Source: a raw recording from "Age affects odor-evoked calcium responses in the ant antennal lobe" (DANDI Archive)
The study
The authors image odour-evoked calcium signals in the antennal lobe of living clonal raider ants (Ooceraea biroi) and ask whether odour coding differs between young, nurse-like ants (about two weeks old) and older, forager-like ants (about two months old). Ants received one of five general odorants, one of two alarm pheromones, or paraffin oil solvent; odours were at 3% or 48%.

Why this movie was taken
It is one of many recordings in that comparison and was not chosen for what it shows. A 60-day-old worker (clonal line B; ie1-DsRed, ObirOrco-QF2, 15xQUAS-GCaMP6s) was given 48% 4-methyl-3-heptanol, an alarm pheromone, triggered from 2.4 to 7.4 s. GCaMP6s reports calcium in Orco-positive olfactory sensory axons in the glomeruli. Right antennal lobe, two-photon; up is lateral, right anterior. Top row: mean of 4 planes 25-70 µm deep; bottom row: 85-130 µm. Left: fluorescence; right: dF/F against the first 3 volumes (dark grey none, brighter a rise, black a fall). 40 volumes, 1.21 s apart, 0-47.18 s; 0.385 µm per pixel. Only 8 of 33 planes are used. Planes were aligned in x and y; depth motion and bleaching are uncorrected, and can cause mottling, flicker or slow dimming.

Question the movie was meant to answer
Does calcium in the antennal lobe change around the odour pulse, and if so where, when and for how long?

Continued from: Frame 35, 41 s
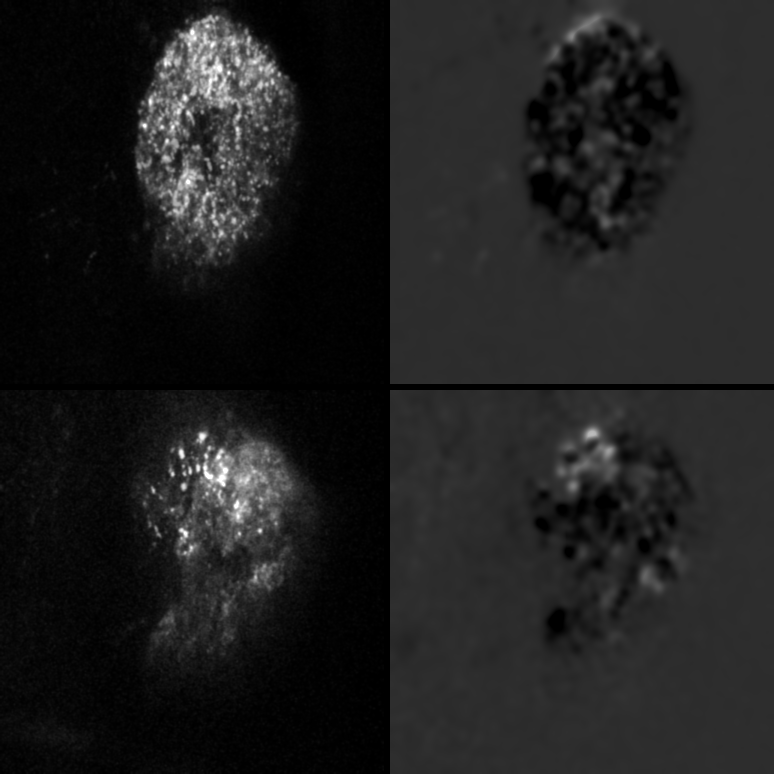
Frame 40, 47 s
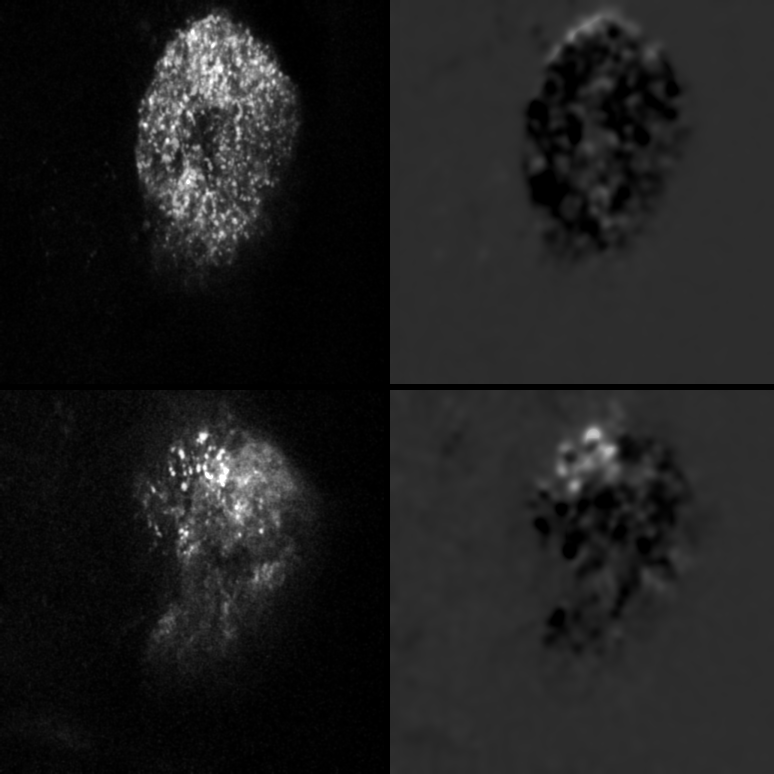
The antennal lobe ends the recording still shifting, with no convincing new odour response in the sampled planes. The deep posterolateral axons alternate, weakening into rises beside falls at 42 and 45 s and recovering at 44 and 46 s, then brighten together at 47 s. An elongated fall medial to them, present from 42 to 46 s, breaks into separate spots in that last volume, probably as a displaced fibre bundle partly returns.

The superficial falls deepen at 46 s and ease by 47 s, while the lateral rim keeps its rise, so both depths move.

The anteromedial terminals hold a faint ring at about 10% until 46 s, then dim almost to baseline about 40 s after the pulse. The last step coincides with movement, so it cannot time the end of calcium clearance. Over the longer span, however, their rise to 16-17 s and slow, uneven fall since then resemble the responses of other workers given this odour. Strong movement makes the size and the end of this ant's response uncertain, and glomeruli outside the sampled planes could have responded unseen.

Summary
Orco-positive sensory neurons carry odour signals from the antenna to glomeruli, where GCaMP6s reports calcium in their axon terminals. At 0 s these axons were at rest. Around the pulse (2.4-7.4 s), a weak rise appeared anteromedially in the deep lobe and formed a ring by about 7 s. It kept growing after the odour ended, peaked near 33% across the region at 16-17 s, then declined to about 10% at 30 s and nearly to baseline at 47 s. An anterior patch beside it rose to about 25% at 16 s and was gone by 28 s. This is probably a focal, slowly clearing pheromone response, modulated by movement.

The posterolateral axons brightened together at 16, 29, 31-34, 39-40 and 47 s. At other times, such as 5, 23 and 38 s, they split into lateral rises beside medial falls, the mark of bright varicosities sliding sideways. The superficial lateral rim often changed with them. Falls spread at both depths but partly reversed, so tilt or depth change contributed alongside any bleaching. Repeated brain movement therefore makes the largest abrupt changes in the recording.

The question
Probably yes: calcium rises in a small anteromedial group of deep terminals, from about 7 s, peaking at 16-17 s and fading over the next 30 s. Three things favour a response over displacement. The climb and decline are gradual overall while the brain jerks, although some dips, as at 36 s, do follow movement. When the posterolateral axons returned to nearly the same position at 5, 7, 11 and 23 s, this region stood at about 5, 6, 24 and 27%. And the same ant's second trial with this odour gave a similar ring in the same place, whereas ethanol did not. Two other older workers also showed compact anteromedial responses lasting tens of seconds, so persistence does not argue against one here. Slow depth drift could still add to the signal, and movement evoked by the pheromone could repeat between trials. The anterior patch may be a second responding glomerulus, with less support. The superficial lobe shows no convincing focal rise, and its lateral rim follows movement. With 8 of 33 planes, other responding glomeruli could be missed.

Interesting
1. The anteromedial response outlasts the pulse by tens of seconds. Confidence that it is a calcium response is moderate. Odour lingering on the antenna or in the air, sustained receptor activity or slow calcium clearance could each prolong it; some fly sensory axons also respond beyond odour offset (PMC5960692). Measuring odour at the antenna, varying pulse length and using a calcium-insensitive reference label would separate these.

2. The brain moves repeatedly after odour onset. That it moves is nearly certain; that the alarm pheromone causes it is a guess, because only about two volumes precede the pulse and the ethanol trial of this ant also shows movement. Muscle contraction or haemolymph pumping could be responsible. Longer baselines, solvent trials and simultaneous video or muscle recording would test whether the pheromone raises the movement rate.

3. The deep posteromedial patch stays mostly dark from early in the recording to 47 s, apart from partly recovering at 17-18 s. Odour-evoked inhibition is possible but unlikely, because the fall began before the pulse and lifted briefly. Displacement is likelier. Motion-corrected volumes would show whether it survives, and blocking GABA receptors could then test presynaptic inhibition.

